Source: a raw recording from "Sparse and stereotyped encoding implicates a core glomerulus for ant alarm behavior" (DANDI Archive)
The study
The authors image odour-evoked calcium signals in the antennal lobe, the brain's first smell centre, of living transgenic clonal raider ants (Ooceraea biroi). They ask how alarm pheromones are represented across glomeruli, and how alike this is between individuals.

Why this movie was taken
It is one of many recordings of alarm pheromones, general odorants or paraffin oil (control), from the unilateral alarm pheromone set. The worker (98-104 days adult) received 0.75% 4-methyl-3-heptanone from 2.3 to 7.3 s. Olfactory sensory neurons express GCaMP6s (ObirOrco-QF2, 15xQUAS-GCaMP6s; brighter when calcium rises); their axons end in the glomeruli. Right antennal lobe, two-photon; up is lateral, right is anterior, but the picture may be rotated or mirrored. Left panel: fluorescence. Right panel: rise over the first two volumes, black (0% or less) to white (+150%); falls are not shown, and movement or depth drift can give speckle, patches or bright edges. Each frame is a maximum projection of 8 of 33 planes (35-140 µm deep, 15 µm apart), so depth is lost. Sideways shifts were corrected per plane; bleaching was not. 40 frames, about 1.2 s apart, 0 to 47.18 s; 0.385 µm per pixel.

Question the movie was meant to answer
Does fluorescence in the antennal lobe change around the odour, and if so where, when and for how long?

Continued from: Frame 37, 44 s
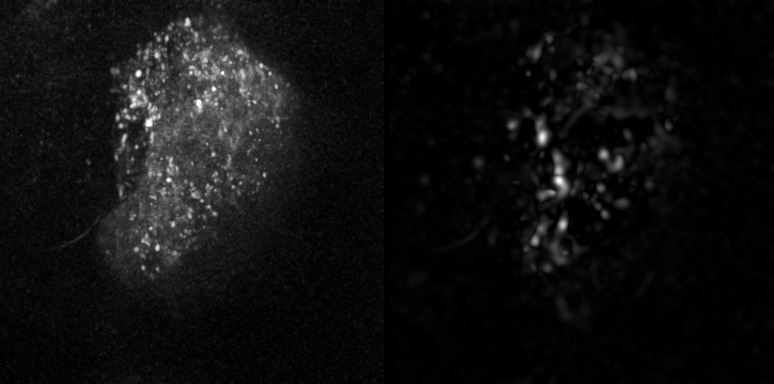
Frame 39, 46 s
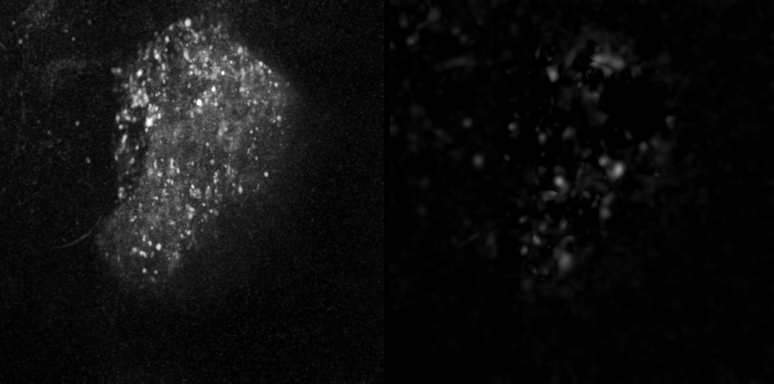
The lobe has probably shifted again by 46 s, about 39 s after the valve closed, this time back toward its earlier arrangement, carrying many sensory terminals out of the sampled depths. At 45 s the terminals at the compact site brighten slightly, as do patches medial to them. One volume later the compact site shrinks to a weaker patch in the same place, and its lateral extension, the spot beyond it and the chain medial to it fade or almost vanish. Fine fibres and scattered specks appear together outside the lobe, and bright spots in the neuropil are exchanged. Axons falling silent would not reveal structures outside the glomeruli, so displacement explains this better than calcium clearance. The loss of the extension, as after 25 s, ties it to tissue position.

The remnant at the compact site is still near 50%, against about 5% before the odour, which allows for calcium still raised there without proving it.

The double-lobed anterior cluster loses about half its rise at 45 s, ahead of the other sites, and stays low at 46 s with one lobe slightly sharper. It had been weakening since about 39 s, so a spontaneous calcium rise dying away is possible, though depth may have hastened the fall.

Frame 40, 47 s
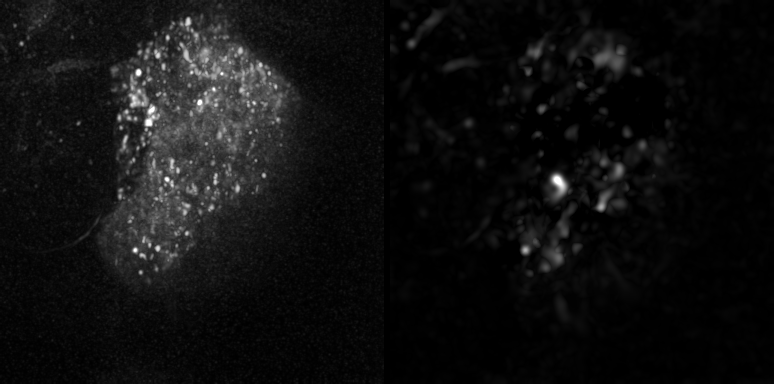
The terminals at the compact site regain one of their strong GCaMP6s rises, curved tail included, about 40 s after the valve closed, so their dimming at 46 s was not a return to rest. Going from a weaker remnant to full strength in one volume fits terminals returning to the sampled depths better than axons firing anew. The lateral extension does not return with them, so it was probably never sustained input. The double-lobed anterior cluster stays weak while the streaked spot medial to it sharpens, as a change of depth could make it. Fibres outside the lobe strengthen in the rise map, so the lobe ends away from its baseline position.

Across the recording, two sites start during the odour. The oval posterior-lateral patch rises to 8 s, fades smoothly and is back to its starting level by about 27 s, so it is the clearest probable calcium response. The compact site is stronger and keeps recurring to the end. Lingering odour or continued firing could hold its calcium up, but its duration cannot be measured, and a lasting offset remains possible. No broad glomerular recruitment is established.

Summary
Olfactory sensory axons carry odour input from the antenna into the antennal lobe, where calcium entry at their terminals triggers release onto projection neurons and local interneurons. GCaMP6s here reports that input, not the lobe's output. Before odour, at 0 s, the terminals showed patchy resting fluorescence and only faint apparent rises. Two sites then rose during the pheromone (2.3 to 7.3 s). An oval patch near the posterior-lateral edge, about 10 by 7 µm, appeared at 5 s, reached about 50% at 8 s, kept its outline and faded smoothly to its starting level by about 27 s. A compact mid-lobe site began at 4 s, reached about 140% at 8 s and fell to 38% at 10 s. It then recurred to the end, strongly at 28, 39 and 47 s, with sharp dips, notably at 15, 22, 35 and 46 s.

Apparent rises elsewhere came and went together throughout, some before the odour and most clearly after 21 s, as bright spots were exchanged and fibres outside the lobe sharpened or faded. The tissue was probably moving through widely spaced planes. A double-lobed anterior cluster appeared at 36 s, was strongest at 38 to 39 s and weakened to the end.

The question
Yes in part: fluorescence rises around the odour at two small sites. The posterior-lateral patch is the more credible calcium signal, from 5 s to roughly 20-25 s, because it keeps its shape and declines steadily while its surroundings flicker (frames at 5, 8, 10 and 15 s). The compact mid-lobe site is stronger, from 4 s to the end, but after the odour it is generally brightest when the lobe is most displaced. In most volumes closest to the starting arrangement it still shows about 30-85%, against about 5% before, yet at 35 s it drops to 12%. Its duration therefore cannot be measured, and a lasting depth offset could contribute. No broad recruitment is established. Few responding glomeruli would be expected: two-month-old workers given a much stronger dose of this ketone showed a median of two (PMC11265976). Weak, widespread or inhibitory responses are not excluded, because the map hides falls and rests on two baseline volumes. A second trial of the same odour in this ant showed no clear odour-timed rise at either matched place, but the lobe lay and drifted differently and the match was loose, so repeatability is open.

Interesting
1. The two odour-timed sites differ: one fades over about 15-20 s, the other recurs for 40 s. Lingering odour, slow receptor shut-off or different receptor types could explain this; in flies too, receptor-axon calcium can outlast an odour (PMC5960692). Confidence is moderate for the first site and low to moderate for the second's persistence. Repeat trials with paraffin oil, all planes, a calcium-independent red reference and an odour sensor at the antenna would separate these.

2. The double-lobed anterior cluster starts nearly 30 s after the odour, holds its shape through several shifts (36 to 40 s) and then declines. It might be spontaneous or delayed sensory input. Confidence is low, since it appeared within one volume and depth also changed. Long no-odour recordings with three-dimensional registration would test it, as would imaging after antennal nerve section.

3. The lobe seems to return to recurring positions, with similar chains and bright spots reappearing (12, 21, 31 and 34 s; also 23, 25 and 41 s). Head muscle, gut or haemolymph movement could push the brain. Confidence is moderate for movement, low for its source. Faster imaging of a red structural marker, with muscle or heartbeat recording, would identify it and show whether odour alters it.

